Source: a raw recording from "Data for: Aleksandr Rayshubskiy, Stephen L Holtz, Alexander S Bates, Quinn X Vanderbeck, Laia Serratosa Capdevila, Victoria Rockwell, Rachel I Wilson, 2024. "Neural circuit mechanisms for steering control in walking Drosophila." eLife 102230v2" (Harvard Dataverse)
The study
The paper concerns neural control of steering. This part of the deposit holds 177 volumetric two-photon trials of the central complex from four experimental and four control flies. Labels suggest GCaMP6f in E-PG compass neurons, with pump puffs (presumably ATP) meant to activate P-EN1 neurons through the ATP-gated channel P2X2; this is inferred.

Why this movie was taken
It is one of many trials, not chosen for its content. Control fly 02, trial 9, inferred to carry P2X2 without a P-EN1 driver and to be tethered on a ball. No puff was logged; puff times are unknown. Top: green is channel 1 (inferred GCaMP6f, brighter when calcium rises), magenta the red detector (source unknown). Bottom: green dF/F of the same field, black-red-yellow-white for 0 to 2.3, relative to each pixel's 20th percentile. 250 frames, 0.2421 s each, 0 to 60.5 s. Each frame averages 3 volumes of 16 planes (nominal step 6 µm), so depths overlap. Smoothed, with fixed contrast and no motion correction, so brain movement can also change dF/F. The neuropil is not named (possibly the ellipsoid body seen obliquely); orientation and scale are unknown. Walking is not shown.

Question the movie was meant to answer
Does the green signal change during the trial in this control fly, and if so where and when?

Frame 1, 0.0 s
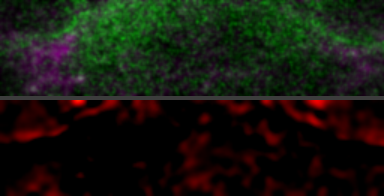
The arching neuropil is probably the ellipsoid body, where compass (E-PG) neurons tile a ring with their arbors. In walking flies, other work shows that one sector of E-PG arbors is active at a time, forming a "bump" that tracks heading. Recurrent excitation and broad inhibition hold it together, while P-EN neurons, driven by turning signals, push it around the ring. ATP puffed onto P-EN cells carrying P2X2 would open those channels and displace the bump. This control presumably lacks P2X2 in P-EN1, so any change should reflect the fly's own turning, visual input, arousal or brain movement. Puff times are unknown.

At the start, the E-PG arbors show no clear bump. GCaMP outlines a broad arch, brighter on the flank beside the stronger red-detector signal, yet dF/F there is near zero. That brightness is therefore this flank's usual low level, probably set by indicator density and arbor overlap across depth rather than by a calcium rise. The opposite half carries only weak, scattered dF/F, which could be slight activity or noise. The strongest dF/F lies in thin bands along the arch's sloping outer margins on both sides, a pattern better explained by a small shift of the brain than by E-PG firing.

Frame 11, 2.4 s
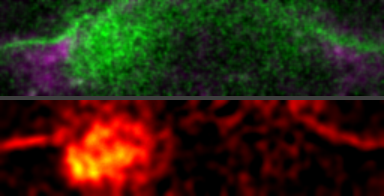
The E-PG arbors now hold one localized patch of high calcium that changes place within about two seconds, as expected of a compass bump. By 0.5 s GCaMP rises strongly at the crown of the arch, where the field cuts it off. The brain sits highest at 0 to 0.2 s, cutting off still more of the crown, so the bump may at first have been outside the field rather than absent. The crown stays active through 1.2 s, then falls to near baseline by 1.7 s, a drop fast enough for firing to have largely stopped there. A weak patch appears at the lower edge of the flank beside the stronger red-detector signal, then climbs and fills the flank by 2.4 s, while the opposite half stays quiet.

The red-detector landmarks settle by about 5% of the field's height over these two seconds, far less than the bump moves, so brain motion cannot explain it. The thin bands are only partly motion: they run along fine GCaMP-labelled processes beside the arch, which also nearly double in brightness by about 1 s and again at 2.4 s. That suggests calcium in these processes, possibly E-PG axons, which in other work leave the ellipsoid body for the bridge and gall (PMC5440168).

The fly's own turning, relayed by P-EN neurons, probably shifted the bump. The low start on the flank and the dim phase leave open a jump or a path outside the field.

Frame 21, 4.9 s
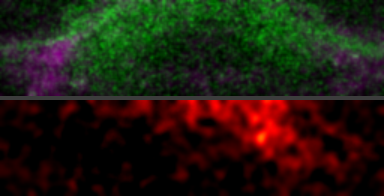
The E-PG bump now travels along the neuropil, from the flank beside the stronger red-detector signal, over the crown, to the opposite shoulder. It stays low on the flank until about 2.9 s, then by 3.2 to 3.6 s its calcium weakens and the lower part fades. By 4.1 to 4.4 s the peak lies near the crown, partly cut off by the field, and by 4.9 s it has crossed to the far shoulder while the first flank is near baseline. The last step looks fastest.

This passage through neighbouring sectors favours a pushed bump over a jump, as when P-EN input excites the sector ahead while inhibition silences the one behind. The fly probably turned, perhaps reversing the earlier shift, though walking is not shown. The bump's dimming may reflect weaker activity, motion blurred by averaging, or partial exit from the field. The flank-side process is brightest near 3.2 s and halves as the bump leaves the flank, while the red-detector landmarks move only about 1% of the field's height, so its band follows E-PG activity rather than brain movement.

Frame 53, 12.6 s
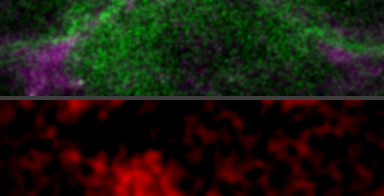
The E-PG bump keeps relocating among the same sectors, so this control's compass activity is far from static. It strengthens on the far shoulder to a peak at 5.3 s, spreads back over the crown by 6.1 s and fades by 6.6 s. A weak patch then holds low on the flank beside the stronger red-detector signal at 7.5 to 8.0 s. The crown switches on abruptly at 8.3 s and peaks at 8.5 s, the strongest activity since the first two seconds. From 9.0 s calcium spreads from the crown down the flank, and by 9.5 to 10.0 s only a faint patch remains near the lower edge. Far-side arbors take over at 10.2 s, forming a moderate shoulder bump by 10.7 s; weak calcium then spreads over the shoulder and crown from 11.4 to 12.1 s, and by 12.6 s a clearer patch sits at the flank's lower edge.

From 8.5 to 11.9 s the order crown, flank, lower edge, far shoulder, crown fits roughly one full rotation through the unseen lower part of the ring, although the weak stages leave this tentative. Red-detector landmarks shift by no more than about 3% of the field's height, so firing has probably changed. Without known P2X2 drive to P-EN1, self-generated turning is the likeliest cause, though undetected puff effects remain possible.

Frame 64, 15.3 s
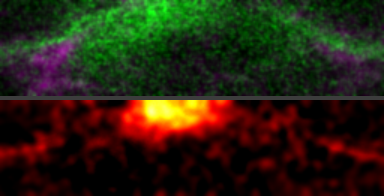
The E-PG compass population goes from a weak, unsettled state to a strong bump at the crown. After 12.6 s the patch at the flank's lower edge gives way to faint calcium over the crown and far shoulder at 13.1 s, and by 13.6 s no clear bump remains. A weak patch then holds on the flank beside the stronger red-detector signal from 14.1 s, firmer by 14.6 to 14.8 s. At 15.1 s weak calcium has moved to the crown, and by 15.3 s dF/F reaches about 1.7 on the flank's side of the crown while the flank is at baseline, so firing relocated and strengthened within half a second.

A fast turn relayed by P-EN neurons is the likeliest driver. In other work bump amplitude varies with the fly's turning speed (PMC5440168), which could explain the gain. The thin lateral processes brighten in the same frame as the crown while the red-detector landmarks stay put, so these bands reflect a shared rise in GCaMP signal rather than a brain shift. An unlogged puff artefact cannot be excluded.

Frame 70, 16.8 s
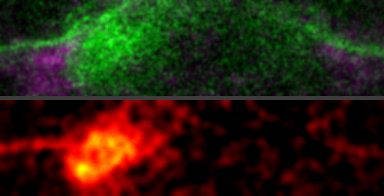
The E-PG bump peaks at the crown, then slides down the flank beside the stronger red-detector signal, reversing the path it took before 4.9 s. Crown dF/F reaches the top of the scale at 15.6 to 15.8 s. By 16.0 s calcium extends down the flank while the crown is still strong, by 16.5 s the crown has mostly faded, and by 16.8 s a compact bump fills the lower flank. The opposite half stays quiet.

Flank arbors thus rise before crown arbors fall, as expected if P-EN input recruits the next sector and inhibition then silences the last. The overlap is partly GCaMP6f's slow decay and frame averaging. The fly probably turned for about a second. The bump looks weaker on the flank, but higher resting fluorescence there lowers dF/F, so firing need not have dropped as much. The lateral processes stay bright throughout, and the red-detector landmarks move by less than 2% of the field's height, far too little to explain this passage.

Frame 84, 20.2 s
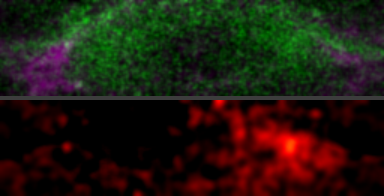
The E-PG bump strengthens in place on the flank, fades there over about two seconds, slips to the lower edge, then reappears on the opposite side. Flank dF/F peaks near 17.3 s. By 18.0 to 18.7 s the calcium is weaker and spreads up toward the crown; at 19.2 to 19.7 s the remaining weak signal lies lower, near the field's edge. This decline outlasts GCaMP6f's usual decay of a few hundred milliseconds, so firing probably waned gradually, as it can when a fly slows or stops.

At 20.2 s dim calcium appears on the far side, as strong below the shoulder as on it, while the flank is at baseline. No crown stage is seen, and leaving by the low edge of one side and entering low on the other favours passage around the unseen lower part of the ring, though a jump remains possible. The flank-side process dims with the flank, as expected if it carries calcium from active E-PG cells. Red-detector landmarks shift by no more than about 2% of the field's height, too little to produce the dimming or the new patch.

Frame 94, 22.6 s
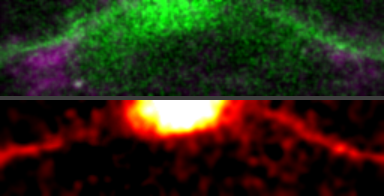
The E-PG bump strengthens on the shoulder, then moves onto the crown and tightens into one intense sector. Shoulder dF/F rises by 20.7 s, so the dim patch at 20.2 s was an early stage of a real bump. By 20.9 s calcium stretches up toward the crown, which saturates the scale by 21.4 s while the shoulder is still active. The peak then creeps toward the flank's side as the shoulder fades, reaching near baseline by 22.6 s.

Crown arbors again rise before those behind them fall, consistent with P-EN drive ahead and inhibition behind. The fly probably turned quickly, then more slowly. This direction matches the 16.8 s slide, so the bump may have passed from flank to shoulder around the unseen part of the ring.

The lateral processes stay dim while the bump is on the shoulder and brighten only as it fills the crown. The red-detector landmarks shift by less than 2% of the field's height, so this is unlikely to be brain movement; the processes probably share calcium with the active sectors, and the crown's dF/F needs no correction for a shift.

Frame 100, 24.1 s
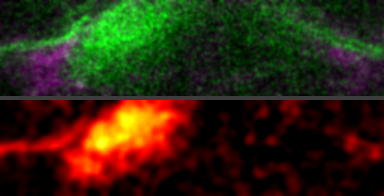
The E-PG bump leaves the crown and slides down the flank beside the stronger red-detector signal, continuing the direction it has held since about 20.7 s. The upper flank's calcium is already rising at 22.8 to 23.1 s while the crown still saturates the scale. The crown then fades from 23.3 s, and by 24.1 s the bump stretches along the flank, its front low and its tail still on the crown's flank side. The opposite half stays near baseline.

This looks slower than the slide before 16.8 s, so the fly probably kept turning the same way, more gently, with P-EN input recruiting each next sector. Peak dF/F drops, yet flank GCaMP remains bright; the flank's higher resting fluorescence probably explains much of the drop, so firing need not have waned.

Both lateral processes peak with the crown at about 23 s; the shoulder-side one then dims while the flank-side one stays bright beside the arriving bump. The red-detector landmarks move by about 1% of the field's height, so neither the bands nor the bump's passage reflects brain motion in the image plane.

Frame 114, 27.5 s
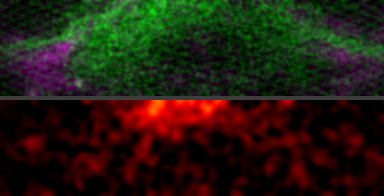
The E-PG bump reverses: it pauses and weakens on the flank beside the stronger red-detector signal, then slides back to the crown and stays there as its calcium fluctuates. At 24.5 to 24.8 s the bump sits slightly lower. By 25.0 to 25.3 s its dF/F has dropped and its upper end already reaches toward the crown, at 25.5 s the peak lies on the crown's flank side, and by 25.8 s crown arbors saturate the scale while the lower flank nears baseline. The return took roughly 0.8 s, passing through neighbouring sectors, and was somewhat faster than the descent. The opposite half stays quiet, favouring a short backward step over a trip around the ring.

The fly probably slowed, then turned the other way, switching which P-EN population drives the bump. An unlogged puff effect remains possible.

Crown calcium then becomes weaker and patchy from 26.2 s, recovers briefly at 27.0 s, and is weak and broad by 27.5 s. The red-detector landmarks stay within about 1% of the field's height and do not blur, so these dips probably reflect weaker or spreading activity, or partial exit through the cut-off crown, rather than brain movement.

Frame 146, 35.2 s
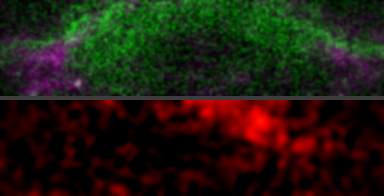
The E-PG bump passes through familiar sectors several times, alternating strong and nearly absent states. From 27.7 s it moves to the far side of the crown with a tail on the shoulder, nears the top of the scale at 28.2 s, then collapses within one sample, leaving faint calcium at 28.7 s. A compact bump fills the flank beside the stronger red-detector signal at 29.9 to 30.4 s and weakens by 31.1 s. The crown switches on from 32.1 s, peaks at 33.0 s and is silent by 33.8 s. After a faint shoulder signal at 34.0 s, a patch rises at the flank's lower edge from 34.3 to 34.7 s and shifts up the flank at 35.0 s, when the shoulder is also weakly active. By 35.2 s the shoulder alone holds a moderate bump.

The order flank, crown, faint shoulder, lower edge fits continued travel around the unseen part of the ring, driven by P-EN input during a turn. The final step from flank to shoulder takes one quarter-second, too fast to tell a jump from a quick passage.

Red-detector landmarks hold within about 2% of the field's height and are not blurred in the dim states at 28.7 and 34.0 s, so the bump itself weakened, straddled sectors or left the field.

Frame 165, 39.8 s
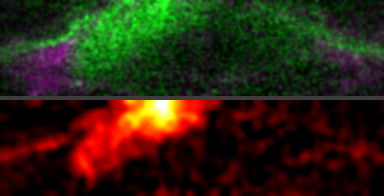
The E-PG bump passes from shoulder to crown to flank, returns to the crown much stronger, then stretches down the flank again. Calcium spans the far crown at 35.5 s, is dim at 36.0 s, then forms a brief, strong patch at the crown at 36.2 s. By 36.7 s it has left for the flank, which firms by 37.4 to 37.7 s. The upper flank and crown lead at 37.9 s, and by 38.4 s the crown is strongly active with the flank near baseline. The peak drifts slightly toward the shoulder by about 39 s. By 39.8 s flank arbors are active while the crown still saturates the scale, as when P-EN input recruits the next sector before the last is silenced.

The fly probably turned one way, back, then the first way again. From 36.4 to 37.4 s the brain shifts by about 3% of the field's height, cutting off more of the crown. The bands seen then are displaced with the landmarks and no brighter overall, so they are motion, and some crown activity may be hidden. The brain is back by 37.7 s, before the crown rises; the lasting crown bump from 38.4 s is therefore probably real, and the lateral processes now brighten in place with it.

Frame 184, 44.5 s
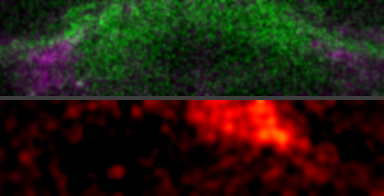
The E-PG bump finishes its descent, fluctuates and wanes on the flank, then resumes fast movement. By 40.6 s the crown has gone quiet and the peak sits low on the flank. Calcium there dips at 41.1 s, recovers by 41.5 s, then fades in place to a faint patch at 42.3 s, which fits a fly that slows or stops. At 42.5 s the upper flank and crown revive, and by 42.8 s the crown is near the top of the scale. It is still strong at 43.0 s as the flank rises, and by 43.2 s the bump is already on the flank and its lower edge, where it stays until 44.0 s. At 44.2 s weak calcium is shared by flank and shoulder, and by 44.5 s the bump spans the crown's far side and shoulder, with the flank at baseline.

The bump lingers at the lower edge before the shoulder lights, so continued travel around the unseen part of the ring is the likelier last step, though a weak reversal over the crown cannot be ruled out. The lateral processes brighten and dim with crown and flank calcium. The red-detector landmarks move by only about 1% of the field's height at 44.5 s, so brain movement hardly affects the bump in the opposite half.

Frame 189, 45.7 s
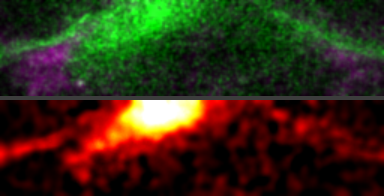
The E-PG bump sweeps from the shoulder over the crown and starts down the flank beside the stronger red-detector signal, intensifying as it goes. Shoulder arbors first strengthen nearly in place at 44.7 s. By 44.9 s activity is split between shoulder and crown, by 45.2 s the crown leads as the shoulder fades, and by 45.7 s the crown's flank side saturates the scale with a weaker extension down the flank.

Overlap between rising and falling sectors again fits P-EN drive ahead with inhibition behind, during a probable fast turn. The direction makes continued travel around the unseen part of the ring more likely for the flank-to-shoulder step before 44.5 s, though a reversal remains possible.

The lateral processes are dim during the shoulder stage and brighten from 45.4 s as the bump fills the crown. The red-detector landmarks stay within 1% of the field's height, so motion does not inflate the crown's dF/F or create the flank extension, which is probably the bump's leading edge.

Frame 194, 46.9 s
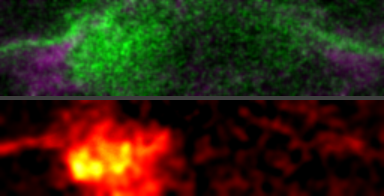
The E-PG bump completes its sweep down the flank beside the stronger red-detector signal. Flank arbors brighten by 45.9 s while the crown still saturates the scale. At 46.2 s calcium is shared along a band from crown to lower flank, with a lower peak, as expected when a moving bump straddles sectors and is blurred by averaging. By 46.4 s the lower flank leads, and by 46.7 s the crown is nearly silent. The bump then keeps edging down, strengthening at the field's lower edge by 46.9 s.

Shoulder to flank took about two seconds in one direction, so the fly probably made a sustained turn that slowed at the end. Flank dF/F stays high despite that region's bright baseline, suggesting firing remained strong. The shoulder-side process dims as the bump leaves the crown while the flank-side one stays bright until 46.7 s. The red-detector landmarks hold within 1% of the field's height, so brain movement does not account for the passage.

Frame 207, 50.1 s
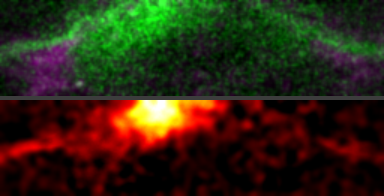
The E-PG bump reaches its lowest point, creeps back up the flank while weakening, then steps quickly to the crown. Calcium peaks at the field's lower edge at 47.4 s and stays low at 47.9 s. By 48.6 s the bump has withdrawn up the flank, and its dF/F falls further by 48.8 to 49.1 s. It recovers slightly at 49.3 s, stretches from flank to crown at 49.8 s, and by 50.1 s crown arbors saturate the scale with the flank near baseline.

The fly probably slowed, turned back gently, then turned sharply, so the opposing P-EN population took over the push. The quiet far half favours this short reversal over a trip around the ring, much as at 25.8 s. A puff artefact remains possible.

The flank-side process dims while the bump is at the lower edge and brightens again once it is back on the flank, before the crown rises, so it follows flank calcium rather than announcing the crown. The red-detector landmarks stay within 1% of the field's height, so the descent to the lower edge and the later switch of sectors both reflect changing activity.

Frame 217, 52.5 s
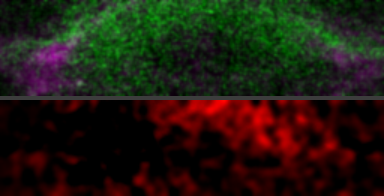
The E-PG bump swings between crown and flank, then collapses and leaves only weak, broad calcium over the crown and far shoulder. By 50.5 s strong activity stretches from the crown down the flank beside the stronger red-detector signal. It dims there by 50.8 s, and by 51.3 s has returned to the crown, with the flank much weaker. The far half stays quiet, so these are probably quick turns one way and back, driven alternately by opposing P-EN populations.

Crown calcium then falls to scattered, weak signal by 51.8 s, too quickly for much continued firing there, with only a faint patch low on the flank through 52.0 s. The lateral processes dim over the same half second, as they do when the bump weakens elsewhere in the trial. Firing may have waned, or the bump may have left through the cut-off crown.

From 52.2 s weak calcium gathers over the crown and shoulder while the flank falls to baseline by 52.5 s. The red-detector landmarks hold within 1% of the field's height, so this is more likely a dim, relocating bump than brain movement.

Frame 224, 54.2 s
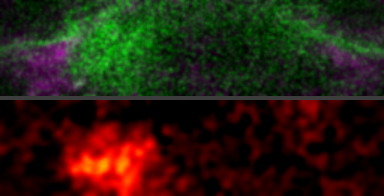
The E-PG bump revives at the crown, crosses to the far shoulder, then reappears on the flank beside the stronger red-detector signal. The crown brightens by 52.7 s and nears the top of the scale by 53.0 s, continuing from the dim crown-shoulder activity at 52.5 s. Calcium already extends down the shoulder at 53.0 s; by 53.5 s the peak lies there as the crown wanes, fitting P-EN drive ahead and inhibition behind. Arbors below the shoulder are weakly active too.

Shoulder calcium fades by 53.7 s. By 53.9 s a weak patch forms at the flank's lower edge, and by 54.2 s it is a strong bump reaching farther up, with crown and shoulder near baseline. The low exit on one side, the low start on the other and the quiet crown favour continued travel around the unseen part of the ring during a fast turn. A jump remains possible. Red-detector landmarks move by about 2% of the field's height at most, so brain motion cannot explain this switch.

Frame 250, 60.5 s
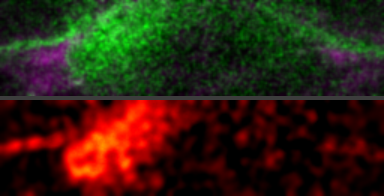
The E-PG bump stays on the flank beside the stronger red-detector signal, between its lower edge and the crown's near side, in every frame to the end of the trial, so heading probably varied less than before. Flank dF/F climbs to about 1.8 at 54.7 to 54.9 s, its strongest of the trial, then falls as the bump reaches toward the crown by 55.2 s. It contracts downward by 56.4 s and weakens by 56.9 to 57.3 s. From 57.8 to 58.6 s the activity meets the field's lower edge; by 59.0 s it is back up the flank, and at 59.8 to 60.0 s it stretches onto the crown's near side, dimming slightly by 60.5 s. The far half stays quiet, favouring small turns back and forth with P-EN input nudging the bump.

The flank-side process doubles in brightness at 54.9 to 55.2 s and fades with the bump, again suggesting that it carries calcium from these sectors. The brain shifts by about 2.5% of the field's height near 58.1 to 58.3 s; the low position there survives allowing for this.

Across the trial, this control's compass signal relocates repeatedly among flank, crown and shoulder. Self-generated turning can explain this, but without puff times or walking data a puff effect cannot be excluded.

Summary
E-PG neurons probably tile the ellipsoid body here, and recurrent excitation and inhibition confine their firing to one bump. In other work, P-EN neurons push that bump around the ring as the fly turns (PMC5440168).

No clear bump was visible at 0 s, but crown arbors were active by 0.5 s. The bump then travelled from flank to crown to shoulder by 4.9 s and kept relocating. It slid from crown to flank at 15.6-16.8 s, waned and slipped to the lower edge by 19.7 s, then passed from shoulder over crown to flank at 20.2-24.1 s. It slid back to the crown by 25.8 s, was weak and broad at 27.5 s, and was strong on the far side of the crown at 28.2 s before collapsing. A similar shoulder-to-flank sweep filled 44.7-46.9 s, and another return reached the crown at 50.1 s. From 54.2 s to 60.5 s the flank held the bump in every frame.

Neighbouring sectors often overlapped during these passages, as expected of a pushed bump. The fly's own turning probably drove it, but walking was not recorded here.

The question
Yes, the green signal changes strongly and repeatedly in this control fly. Calcium rises in one sector at a time: the flank beside the stronger red-detector signal (17.3, 46.9, 54.9 s), the crown (0.5, 8.5, 15.6, 22.8, 33.0, 39.4, 50.1 s) or the opposite shoulder (5.3, 10.7, 20.7, 44.7, 53.5 s). The weak states at 13.6, 28.7 and 33.8 s show how far activity can fall within the field.

The movie answers whether, where and when the signal changes. Brain position varies by a few per cent of the field's height (most at 0-1.5 and 36.4-37.4 s), far less than the bump moves, but the cut-off crown and lower ring hide some transitions. It cannot show the cause. A second trial from this fly without logged puffs relocates about as much. In one other control fly, logged puffs were not followed by larger changes than usual, whereas in one fly with P2X2 in P-EN1 they were; this favours spontaneous turning, but weakly, because the control's signal was faint. Puff times and walking data are still needed here.

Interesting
1. Thin GCaMP-labelled processes beside the arch brighten with the bump, most when it is on the flank or crown and little when it is on the shoulder. Their total brightness varies up to threefold while red-detector landmarks barely move, and it does not lead the bump. They may be E-PG axons carrying calcium from active sectors. Confidence is high that most of this is not in-plane motion and low for the identity; single-plane imaging and sparse labelling would test it. The displaced bands at 0 and 36.7 s are real brain shifts.

2. The bump sometimes wanes over about two seconds (17.3-19.7 s, and more fitfully 40.6-42.3 s), then activity strengthens in another sector. The network may keep a weak heading signal that still updates during quiet periods, or lose and rebuild it. Confidence is low; faster imaging of the whole ring, compared with measured turning, would distinguish these.

3. Several flank-shoulder switches have no crown stage but involve the lower edge (19.2-20.7, 44.0-44.7, 53.5-54.2 s). The bump may be completing rotations through the unseen lower ring, so the compass could turn full circle several times in this minute. Confidence is moderate; a field containing the whole ring would settle it.

